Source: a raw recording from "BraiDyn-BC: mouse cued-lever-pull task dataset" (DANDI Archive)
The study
25 water-restricted, head-fixed mice were trained over 15 sessions to pull a lever with the right forelimb within 1 s of a tone and hold it for a water drop. The collection was made to relate cortex-wide activity to movement and to changes in behaviour during learning.

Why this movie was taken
It is one routine excerpt among many, not chosen for what it shows. Awake female VGluT1-Cre::Ai162 mouse VG1-GC#125, training day 6. Wide-field imaging through intact skull; GCaMP6s in excitatory neurons reports population calcium, not single cells. Olfactory bulbs at top, visual cortex at bottom, left hemisphere on the left. Left panel: blue-excited fluorescence, fixed contrast. Right panel: blue minus violet dF/F against each pixel's 25th percentile in the clip, -5.7% (black) to +42.9% (white); some blood-flow signal remains on vessels. 199 frames, 0-59.4 s; each averages 9 raw frames (about 0.3 s), so faster changes blur. Spatial scale not recorded. Tone 3.8 s, water 4.3 s; lever pulling 0.0, 4.3-12.0, 14.3-14.9, 16.6-17.4, 20.1-21.2, 24.0-25.3, 26.9-30.5, 33.1-36.3, 39.0-41.7, 44.1-46.4, 48.2-49.6, 52.0-52.9, 55.0-58.0 s. Licks 3.4-12.0 s, then briefly around most later bouts.

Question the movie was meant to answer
Does activity across the dorsal cortex change around the tone, water, pulls and licks, and if so where and when?

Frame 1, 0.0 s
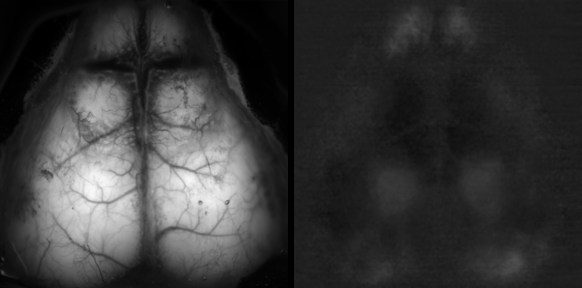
The dorsal cortex of an awake mouse is seen through the skull: olfactory bulbs in front, then frontal motor, somatosensory, parietal/retrosplenial and visual areas in each hemisphere. Excitatory neurons carry GCaMP6s, which brightens when spiking and synaptic input raise intracellular calcium, so each pixel pools many cell bodies and much neuropil. The indicator decays slowly, over hundreds of milliseconds or longer, and blood absorbs light; the violet subtraction removes only part of that. In other work, tongue and forelimb movements recruit motor and somatosensory cortex in both hemispheres, and reward and arousal spread activity further. The clip tests whether a tone, water, pulls and licks do this here, in an animal still learning on day 6.

At the start the cortex is quiet but not silent. Frontal and central cortex sits near its low reference level, while the olfactory bulbs are modestly raised, perhaps with sniffing. A matched pair of weak patches lies in both hemispheres, probably around hindlimb/trunk somatosensory or adjoining parietal cortex, and posterior visual cortex is slightly raised, more on the right. The symmetry suggests shared drive, perhaps posture or body movement. A lever pull is logged at this moment, but without earlier frames these patches cannot be tied to it.

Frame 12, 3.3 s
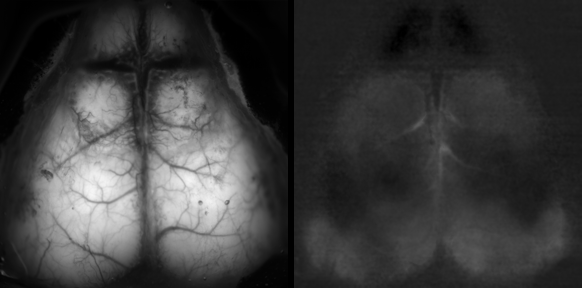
The cortex moves through shifting, mostly bilateral activity patterns with no tone or water yet, so this is spontaneous or movement-related drive. The paired central patches fade within about 0.6 s, as expected for a brief volley, perhaps tied to the pull logged at the start. As they fade, lateral strips in probable barrel cortex rise weakly on both sides (4-5% at 0.3-0.9 s), perhaps with whisking, and visual cortex peaks near 0.6 s, more on the right. By 1.5-1.8 s, somatosensory/parietal cortex sinks below reference on both sides while a medial strip, probably medial motor to retrosplenial cortex, rises. The lateral low then fills in, and probable retrosplenial cortex peaks near 10% at 2.7 s, leaving weak activity across frontal and posterior cortex by 3.3 s. Such sequences resemble the shared cortical fluctuations seen in other awake mice as arousal and posture vary; the load sensor reads low over the first 2 s, so vigorous body movement is unlikely then.

The olfactory bulbs are below reference by 1.5 s, perhaps because sniffing changed. At 3.3 s the sagittal sinus and its feeding veins brighten abruptly; this is probably residual blood signal or slight brain movement as licking begins, not neuronal firing.

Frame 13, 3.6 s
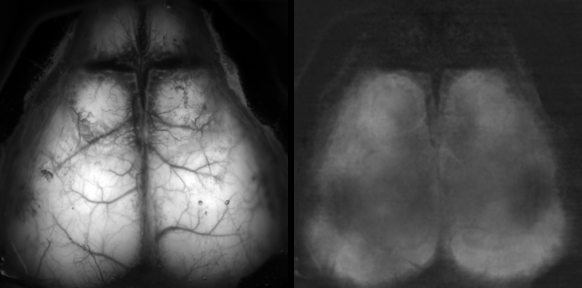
Excitatory populations across both hemispheres become active together within one 0.3 s frame, most strongly in anterolateral frontal and adjoining somatosensory cortex, more on the left, and in posterior visual cortex. Licks are logged from 3.4 s and the next pull only from 4.3 s, so tongue and jaw movement, with the arousal that accompanies it, is the likeliest drive; orofacial motor and sensory areas lie anterolaterally in other mice. The tone at 3.8 s may fall within this frame's average, but it would leave GCaMP6s little time to rise. The visual rise more probably reflects arousal or movement than a visual stimulus.

The increase is not uniform: a posterolateral patch on each side, perhaps barrel cortex, stays comparatively low, and medial cortex rises only modestly. The olfactory bulbs return to about reference, possibly as sniffing changes. The veins stand out less only because the tissue rises to meet them; the sinus itself stays about as bright as before, so this frame cannot tell brain movement from a blood-volume change.

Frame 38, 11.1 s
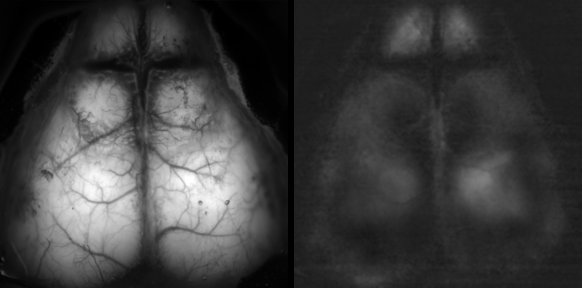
Excitatory populations across both hemispheres hold a strong shared peak from about 3.9 to 4.8 s, then fall sharply by 6.0 s. Anterolateral frontal cortex has nearly nine-tenths of its peak by the 3.9 s frame, before water and pulling at 4.3 s, so those cannot have started the rise; licking from 3.4 s and the tone at 3.8 s remain tangled. Somatosensory cortex near the forelimb area is the strongest and most lopsided region, 22% on the left against 10% on the right at 3.9 s and 28% against 12% at 4.2 s. That is the side a right-forelimb movement predicts, and it appears before the lever logs a pull, so reaching or preparation is likely. Medial frontal cortex stays lower. Pulling and licking continue to 12.0 s, so the collapse suggests the broad drive marks onset, reward or arousal rather than ongoing movement.

A paired focus in probable hindlimb/trunk somatosensory or adjoining parietal cortex builds more slowly, to about 23% at 4.8 s, and persists, stronger on the right through 11.1 s. Posture or left-limb bracing may contribute.

The olfactory bulbs rise later, standing out by 6.6-7.2 s and strongest around 9.9-10.5 s, perhaps as sniffing changes. The sagittal sinus stays bright for several seconds before fading, which fits residual blood signal better than a brief brain movement.

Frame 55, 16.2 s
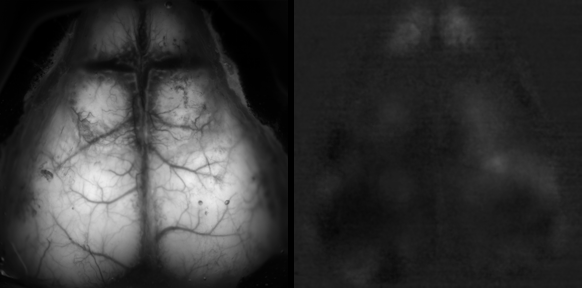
Excitatory populations now show a smaller version of the earlier sequence: a frontal and lateral rise around a pull, then a focal parietal/somatosensory phase as it fades. When the long pull and licking end at 12.0 s, most of the cortex falls to about reference by 12.9 s. The paired foci outlast it, so they do not simply report holding the lever; posture or limb repositioning could sustain them, helped by slow GCaMP6s decay.

By 13.8 s these foci have dimmed and lateral somatosensory cortex rises on both sides, more on the left. Frontal cortex joins by 14.1 s, when licking is logged and just before the pull at 14.3 s, so orofacial movement, whisking or preparation could drive it. It peaks at 14.4 s at about half the level after the tone and water. The foci climb again from 14.4 s and outlast the frontal rise, which has collapsed by 15.3 s; at 16.2 s mainly a small right somatosensory focus remains.

The olfactory bulbs dim to about reference by 14.7 s and recover by 15.3 s, perhaps with changing sniffing. The brief vein brightening at 14.4 s is probably blood signal or movement.

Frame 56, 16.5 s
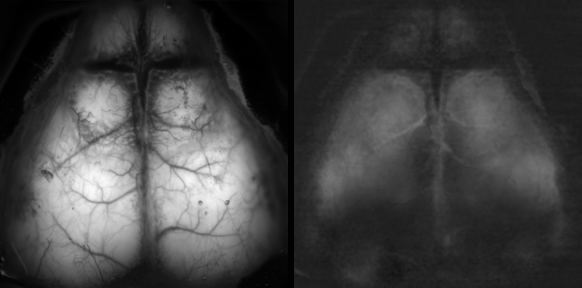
Excitatory populations in frontal motor and lateral somatosensory cortex switch on together in both hemispheres within one 0.3 s frame, around the pull logged at 16.6 s and licking logged from 16.5 s. The frame's average straddles both, so preparation cannot be separated from movement and its sensory feedback. The rise is strongest far laterally, probably in whisker or orofacial somatosensory cortex, and is nearly matched on the two sides. A right-forelimb command alone should favour the left hemisphere, so tongue and jaw movement, whisking or whole-body bracing probably adds to it.

This resembles the recruitment around the 14.3 s pull, supporting a repeatable link with pull or lick onset. Unlike at 3.6 s, posterior visual cortex stays near reference and medial parietal cortex changes little, so the drive is more sensorimotor than cortex-wide; with no new tone or water, arousal may be smaller. The right somatosensory focus no longer stands out from this broader activity.

The olfactory bulbs dim only slightly. Sudden brightening along the sagittal sinus and veins fits brain movement or residual blood signal, but the blood correction removes only a small part of the raw tissue rise, so most of it is probably neuronal.

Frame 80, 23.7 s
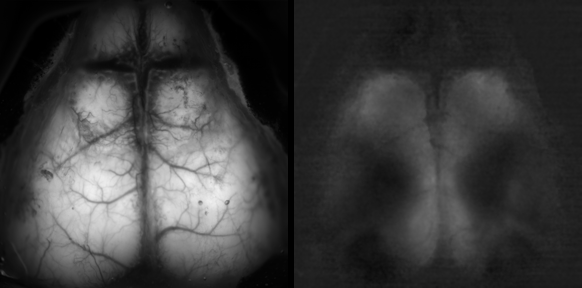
Excitatory populations alternate between a sensorimotor pattern around pulls and medial or patchy patterns between them. During the 16.6-17.4 s pull the paired foci rise with frontal cortex, then outlast it slightly. By 18.9 s these foci are below reference while medial frontal cortex rises, more on the left, with a weak left barrel patch. Frontal and lateral cortex switch on again with the 20.1 s pull, stronger on the left, and licks are logged from 19.8 s; the foci join within 0.3 s and peak by 20.7 s, during the pull, and nearly everything is quiet by 22.5 s. Foci that start early in the pull are better explained by limb or trunk movement feedback than by repositioning after release.

At 23.1 s small paired patches in medial frontal and probable barrel cortex light up together, perhaps with whisking. At 23.7 s, just before the 24.0 s pull, anterolateral frontal cortex and a medial strip reaching probable retrosplenial cortex are active while somatosensory cortex stays near or below reference. The tissue flanking the sinus brightens more than the sinus itself, favouring neurons over blood. It resembles 1.8 s, so it may reflect quiet waiting or preparation; the load sensor is low over 22-24 s, which fits little body movement.

The olfactory bulbs are raised at 21.3-22.5 s but low at 18.9, 20.1 and 23.7 s, perhaps as sniffing changes between pulls.

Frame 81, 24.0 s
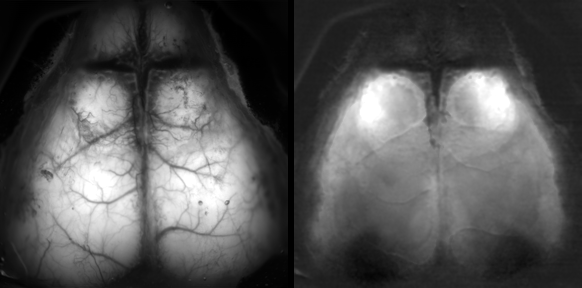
Excitatory neurons in anterolateral frontal cortex surge together in both hemispheres as the 24.0 s pull begins, reaching the top of the dF/F scale within one 0.3 s frame. The surge is centred where weaker frontal activity was already present at 23.7 s, which favours preparation over quiet waiting for that frontal component, although one trial cannot prove it. In other mice this region carries a lick motor plan (PMC8285666), and licks are logged here from 24.0 s; with near-equal sides, tongue or jaw movement probably contributes alongside the right-forelimb command.

Somatosensory cortex rises from about reference to a moderate level, and the lateral margins rise too, so the medial strip no longer stands out. Movement commands or sensory feedback could drive this, but the frame average cannot order them. Posterior visual cortex stays low on both sides, unlike at 3.6 s, arguing against uniform cortex-wide arousal. The olfactory bulbs stay low. Thin vessel outlines suggest slight brain movement, too little to explain the broad frontal surge.

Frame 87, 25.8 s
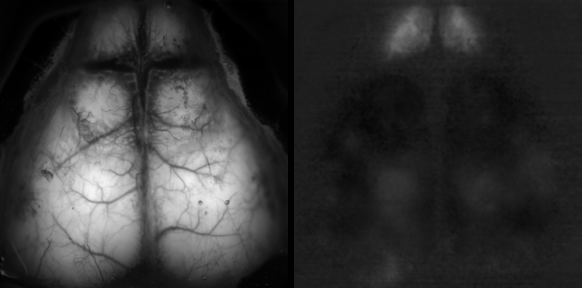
Excitatory populations go from the frontal surge at pull onset to a somatosensory/parietal pattern, the fourth such repeat without a cue. Anterolateral frontal activity loses about 40% by 24.3 s, is weak by 24.9 s and falls below reference by 25.5 s, so it marks movement or lick initiation more than holding, which lasts to 25.3 s. It halves in about 0.4 s, quick for GCaMP6s, which implies that firing in this population stops soon after onset; raw blue fluorescence falls in step, so blood correction does not create the drop.

The paired foci separate out by 24.6-24.9 s, mainly because they decline more slowly than their surroundings, and fade by 25.8 s. They were already raised at pull onset, so repositioning after release cannot be their only cause; sustained limb or trunk feedback, or simply slower decay, is more likely. The left focus is now slightly stronger, as a right-limb pull would predict, unlike the right bias at 11.1 s.

The olfactory bulbs rise by 25.2 s and peak near 25.5 s as frontal cortex falls quiet, perhaps as sniffing resumes.

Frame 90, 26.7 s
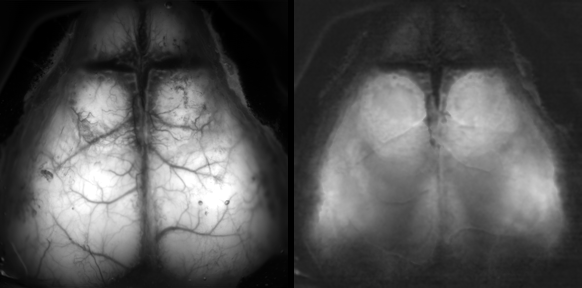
Excitatory populations in frontal motor and lateral somatosensory cortex surge together in both hemispheres around the pull logged at 26.9 s. This fifth uncued pull-related rise starts from a very low state: at 26.1 s the parietal foci have gone and lateral cortex lies below reference. By 26.4 s a posterolateral patch, probably barrel cortex or the visual area beside it, lights up on each side at about 4%, while frontal cortex is still quiet. One frame later barrel cortex near these patches reaches 26-30%, so whisking or orofacial movement probably begins before the pull. Frontal command and movement feedback cannot be ordered within that 0.3 s average.

Unlike at 24.0 s, medial frontal cortex (about 30%) exceeds anterolateral frontal cortex (about 23%) and barrel cortex matches it, suggesting a different mix of movements, with more whisking and less licking; a lick is logged only at 27.0 s. Posterior visual cortex stays low, again arguing against uniform arousal. The olfactory bulbs dim from 26.4 s, before the surge, perhaps as sniffing changes. Outlined vessels and tissue edges indicate slight brain movement, but blue-excited fluorescence brightens just as strongly and broadly, so the rise is mainly neuronal.

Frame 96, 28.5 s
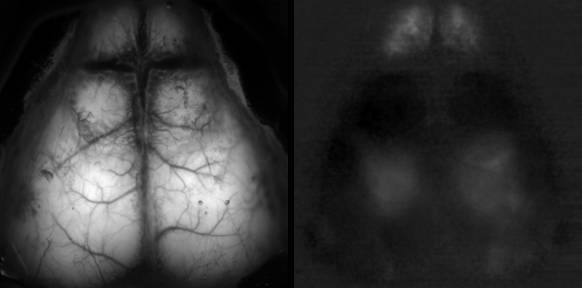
Excitatory populations again shift from a brief surge around pull onset to a somatosensory/parietal pattern, now while the lever is still being pulled (until 30.5 s). Frontal activity weakens by 27.0 s, collapses by 27.3 s and lies below reference by 27.9-28.5 s. The probable barrel patches outlast it slightly, lingering on the right at 27.6 s, perhaps because whisking or facial movement continues. Anterolateral activity halves in about 0.5 s, roughly what GCaMP6s decay allows if firing simply stops after onset.

The paired foci stand out from 27.3-27.6 s mainly because they decline more slowly than their surroundings. Their presence early in this longer bout fits sustained limb or trunk feedback better than repositioning after release. Frontal neurons may be inhibited or simply lose their drive; raw blue fluorescence falls to the same depth as the corrected signal at 28.5 s, so delayed blood inflow does not account for this low.

The olfactory bulbs rise from 27.9 s and reach 8-9% as frontal cortex quiets, repeating the earlier sequence; resumed sniffing is a plausible cause.

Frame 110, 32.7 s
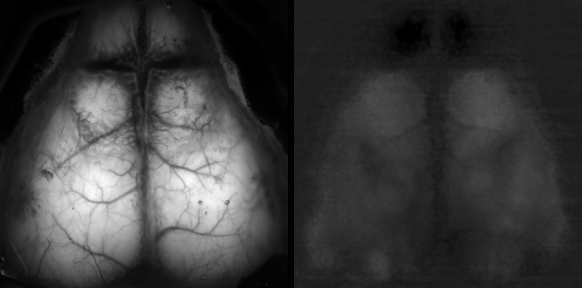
Excitatory populations re-engage frontal cortex briefly within the pull, return to a somatosensory pattern, then pass through a posterior visual phase to a frontal rise before the next pull. The paired foci weaken by 29.1 s, as the sinus and veins brighten (probably blood signal or brain movement). At 29.4 s anterolateral frontal and lateral cortex rise to about 6% on both sides while medial frontal cortex stays low. A lick is logged at 29.2 s with the lever still held, so tongue and jaw movement is the likeliest drive. By 30.0 s the foci strengthen and extend posterolaterally into probable barrel cortex on both sides, perhaps with renewed limb and whisker movement.

After release at 30.5 s the foci are lost by 31.2 s, consistent with feedback tied to pulling, although they outlasted the first long pull. Visual cortex then rises on both sides and peaks near 32.1 s while somatosensory cortex sinks below reference, perhaps an arousal or eye-movement change between pulls.

At 32.7 s frontal motor cortex is active in both hemispheres, about 0.4 s before the 33.1 s pull and before the next logged lick; a weak right-sided rise was present at 32.1 s. This lead supports preparation, though postural or facial movement could also begin early. The olfactory bulbs fall after 30.6 s to below reference before frontal cortex rises, again suggesting changed sniffing.

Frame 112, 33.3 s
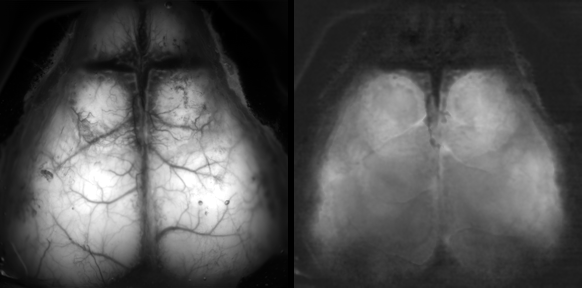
Excitatory neurons across frontal motor and lateral somatosensory cortex surge around the 33.1 s pull, growing out of the weak bilateral activity already present at 32.7 s. Like the surge at 24.0 s, this supports a preparatory frontal component. At 33.0 s anterolateral frontal cortex is equal on the two sides, but medial frontal, somatosensory and barrel cortex are stronger on the right and reach the top of the dF/F scale. That is the opposite of what a right-forelimb command alone predicts, so orofacial movement, left-limb bracing or posture probably adds to it; licks are logged from 33.2 s.

Lateral somatosensory cortex, probably including whisker and face areas, rises in the same frame. By 33.3 s frontal activity has lost over 40% while the far-lateral strip declines less and now roughly matches it, perhaps because movement feedback outlasts the initiating command. The parietal foci have not yet separated out, and posterior visual cortex stays much lower, again arguing against uniform arousal.

The olfactory bulbs move from below reference to about reference by 33.3 s. Veins stand out more at 33.3 s, so residual blood signal or brain movement contributes along them, though raw blue fluorescence confirms the tissue surge.

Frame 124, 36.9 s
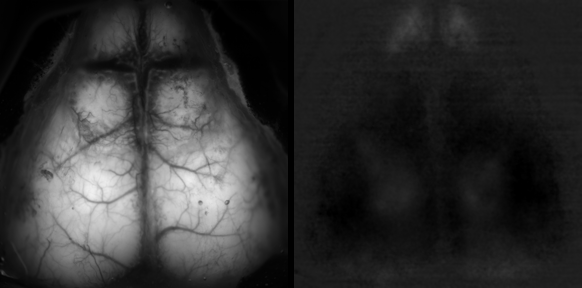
Excitatory populations again pass from the onset surge to paired somatosensory/parietal foci, but here sensorimotor cortex re-engages before the pull ends at 36.3 s. By 33.9 s the surge has largely subsided, leaving small lateral patches, probably whisker or face cortex. By 34.5 s the foci dominate, while frontal and posterolateral cortex sink. The left focus is about twice the right at 35.1 s, as right-limb feedback would predict, and the load sensor averages its highest level of the clip over 34-36 s.

From 35.4 s anterolateral frontal and lateral cortex rise on both sides, reaching about 10% at 35.7 s and sparing medial frontal cortex, then fade by 36.3 s. A lick is logged at 35.3 s with the lever still held, so tongue and jaw movement probably drives this, as around the 29.2 s lick; frontal activity is not confined to bout onset. The foci change little with it, persist at 36.3 s and almost vanish by 36.9 s, fitting limb or trunk feedback that ends with release.

Posterior visual cortex brightens locally, most on the left at 34.5-35.1 s, perhaps with eye movement or arousal. The olfactory bulbs are below reference until 34.2 s and peak by 34.8-35.1 s, perhaps with sniffing.

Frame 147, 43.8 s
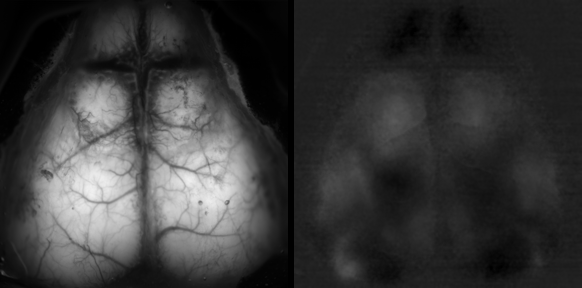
Excitatory populations run through another pull cycle, with a probable whisker pattern before and after it. At 37.5-37.8 s medial frontal patches and lateral patches reaching barrel cortex rise together on both sides while the foci are below reference, with no pull or lick logged. By 38.1 s only a weak frontal and medial rise remains and somatosensory cortex is low, resembling waiting at 23.7 s, but fainter. Anterolateral frontal and lateral cortex rise from 39.0 s, with licks logged from 38.8 s and the pull from 39.0 s. The paired foci climb more slowly, from about 4% at 39.0 s to 19% at 40.2 s, so they receive input after frontal onset, and at 41.4 s they dominate during the pull, fitting limb or trunk feedback.

After release at 41.7 s the foci fall below reference by 42.3 s, and at 42.6 s compact medial frontal and probable barrel patches light up on both sides, barrel stronger on the right. In other mice barrel cortex innervates frontal whisker motor cortex, whose stimulation protracts the whiskers (PMC5798595), and the load sensor is low over 42-44 s, so whisking without much body movement is a good guess. These patches fade by 43.2-43.5 s. A new frontal and lateral rise at 43.8 s, slightly stronger on the left, comes just before the 44.1 s pull, consistent with right-forelimb preparation.

The olfactory bulbs are already raised at 40.2 s with lateral frontal cortex still active, so their rise does not require frontal quiet.

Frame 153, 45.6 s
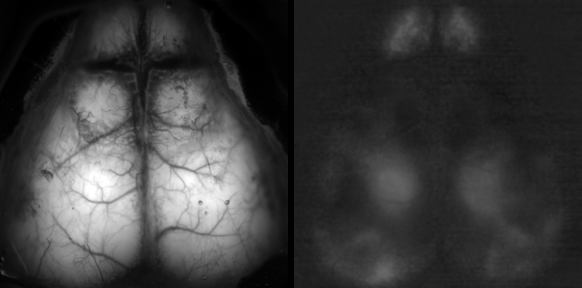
Excitatory populations turn the weak frontal activity before this pull into a bilateral surge at its onset, then hand over to the paired somatosensory/parietal foci. The surge at 44.1 s grows over the medial frontal patches already active at 43.8 s and is stronger on the left in anterolateral frontal and lateral cortex, a third case favouring preparation and one that fits a right-forelimb command. Lateral cortex joins on both sides, probably with face or whisker movement, and licks are logged from 44.2 s, while posterior visual cortex stays low.

Frontal activity fades over about 1 s, halving in about 0.5 s, a pace compatible with GCaMP6s decay. Its medial part dims first, leaving anterolateral cortex weakly active at 45.0 s. The left focus strengthens slightly between 44.7 and 45.3 s while its surroundings fall, so fresh limb or trunk feedback is likelier than slow decay alone; the lever is still pulled.

Posterior visual cortex forms a weak arc on each side from 45.0 s, perhaps higher visual areas. The olfactory bulbs rise at 45.3 s, again late. The sinus stays bright at 44.7 s as the tissue falls, suggesting residual blood signal.

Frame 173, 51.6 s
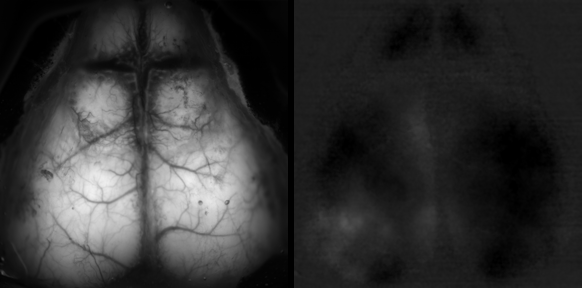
Excitatory populations complete another pull cycle, then repeat the probable whisker pattern between pulls. The paired foci persist at 46.5 s, about when the lever is released, and are gone by 47.4-47.7 s, when lateral somatosensory cortex lies below reference. Frontal cortex is still quiet then and only faintly raised (2-5%) at 48.0 s, just before the 48.2 s pull, yet frontal and lateral cortex are broadly active by 48.3-48.6 s, with licks logged from 48.1 s. Any preparation here was therefore brief or weak. The foci rise with the pull to 7-10% at 48.6-48.9 s and stand out by 49.5 s as frontal cortex fades, alongside a lateral whisker or face patch, stronger on the left.

After release, at 50.7 s, paired medial frontal and probable barrel patches are active while the foci are lost and visual cortex falls below reference. This repeats the pattern at 23.1, 37.5 and 42.6 s, and the load sensor is again low over 50-52 s, which strengthens the whisking guess. At 51.6 s, 0.4 s before the next pull, a medial strip and a left posterolateral patch remain while somatosensory cortex is suppressed. Without the anterolateral frontal activity of 23.7 s, this looks more like waiting than preparation.

The olfactory bulbs again rise late in pulls and fall between them, possibly with sniffing.

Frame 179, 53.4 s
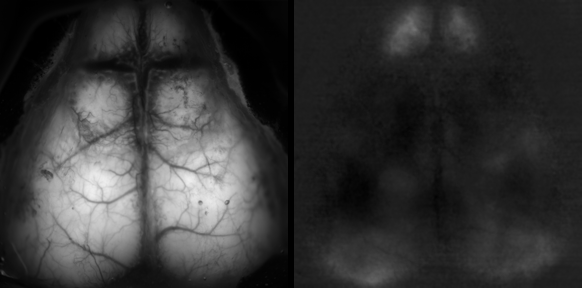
Excitatory populations across both hemispheres surge within one 0.3 s frame at 51.9 s, around the 52.0 s pull, with no anterolateral frontal build-up visible at 51.6 s. This supports reading that moment as waiting, though preparation shorter than a frame would be missed. Unlike most uncued pulls described so far, posterior visual cortex joins frontal and lateral cortex strongly, while parietal cortex rises less. The breadth recalls 3.6-4.8 s, so a cortex-wide response needs neither tone nor water. The load sensor averages only its session mean over 52-54 s, no more than for other pulls, so an arousal change is at least as likely as a larger movement; licks are logged from 52.1 s.

The surge fades over about 1.2 s, plausible for GCaMP6s decay. The somatosensory/parietal focus emerges at 52.5-52.8 s, declining more slowly than its surroundings. It is clearer on the left, fitting right-limb feedback, and nearly gone by 53.4 s, after release at 52.9 s. Visual cortex outlasts frontal cortex, more on the left, perhaps through lingering arousal or eye movement.

The olfactory bulbs rise from 52.8 s, again late. Darkened veins and sinus at 52.8-53.1 s suggest residual blood signal.

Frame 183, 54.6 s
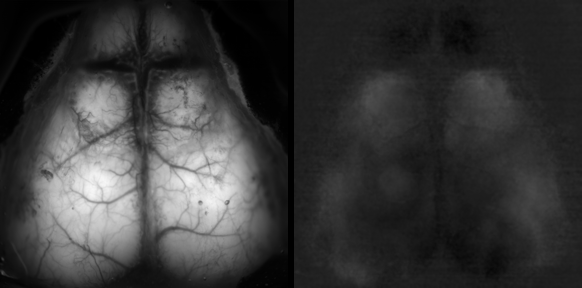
Excitatory populations first fall into a deep low shared by both hemispheres, then frontal cortex re-engages before the 55.0 s pull. By 54.0 s most frontal, somatosensory and parietal cortex lies below reference, lowest on the left, while posterior visual activity fades. Lost movement drive or inhibition after the large 51.9 s surge could explain it; raw blue fluorescence falls to about the same depth as the corrected signal, so lingering extra blood is not evident as the cause.

At 54.3 s a band of anterolateral frontal cortex, reaching toward probable face areas, lights up on both sides while medial and parietal cortex stays low. By 54.6 s this band dims as activity spreads into medial frontal and lateral somatosensory cortex. No lick contact is logged between 52.4 and 56.3 s, so contact licking does not explain the band. Its 0.7 s lead fits preparation for the pull, though near-equal sides leave room for jaw, face or tongue movement that never reached the spout. The left parietal focus is again faintly visible during this spread, before any pull, so it need not report lever holding.

The olfactory bulbs begin dimming at 53.7 s, before the frontal rise, and end below reference.

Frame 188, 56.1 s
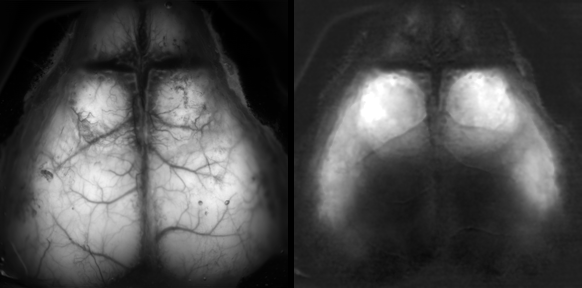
Excitatory populations are recruited twice within this one pull (55.0-58.0 s), in two different patterns. The 54.9 s surge at pull onset joins frontal, lateral and parietal/somatosensory cortex on both sides, growing from the frontal spread at 54.6 s, with no lick contact logged. It halves in under 0.3 s and is back to about reference by 55.8 s, faster than GCaMP6s decay alone should allow. Raw blue fluorescence peaks as high as the corrected signal, so blood correction did not create the surge, but blood absorption, seen as darkened veins and sinus, may hasten the apparent fall.

At 56.1 s anterolateral frontal cortex, near-equal on the two sides, and a lateral band of probable face and whisker cortex surge together, while parietal and visual cortex stay low. A lick is logged at 56.3 s, within this frame's average, with the lever already held. The contrast favours tongue, jaw or whisker movement for the second surge, with limb and trunk movement added to the first. As at 35.7 s, frontal drive is not confined to pull onset.

The left parietal focus is only faint at 55.5 s and gone by 55.8 s with the lever still pulled, so the foci do not simply report holding. The olfactory bulbs rise slightly at 55.5-55.8 s, then dim with the second surge, perhaps as sniffing changes.

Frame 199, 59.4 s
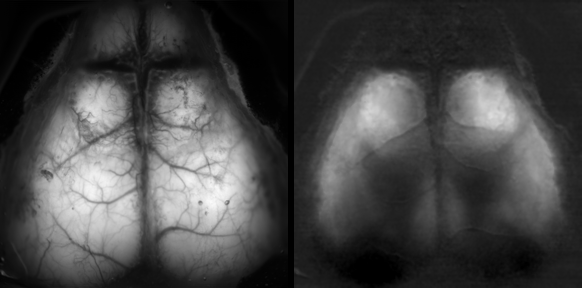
Excitatory populations finish the second recruitment within this pull with the usual handover, then surge again with no pull logged. By 56.7 s frontal activity has dropped and spread thinly, while lateral whisker or face patches and the foci stand out; the sinus and veins brighten, probably from residual blood signal or brain movement. The paired foci rise from about 1% at 56.1 s to about 14% at 56.7 s, roughly half a second after frontal cortex, and the left one then holds at 15-16% to 57.9 s as its surroundings fall, so fresh input is likelier than slow decay. Their return after the second surge ties them to movement episodes rather than steady holding. They fade after release at 58.0 s, and most of the cortex lies below reference by 58.8 s.

At 59.4 s anterolateral frontal and lateral cortex rise on both sides while parietal and visual cortex stay low, much as at 56.1 s, with a weak medial, probably retrosplenial strip as at 23.7 s. No lick is logged either, so preparation, whisking or silent orofacial movement could drive this; the clip ends too soon to tell. The olfactory bulbs again rise late, peak near 58.2 s and dim with the new surge.

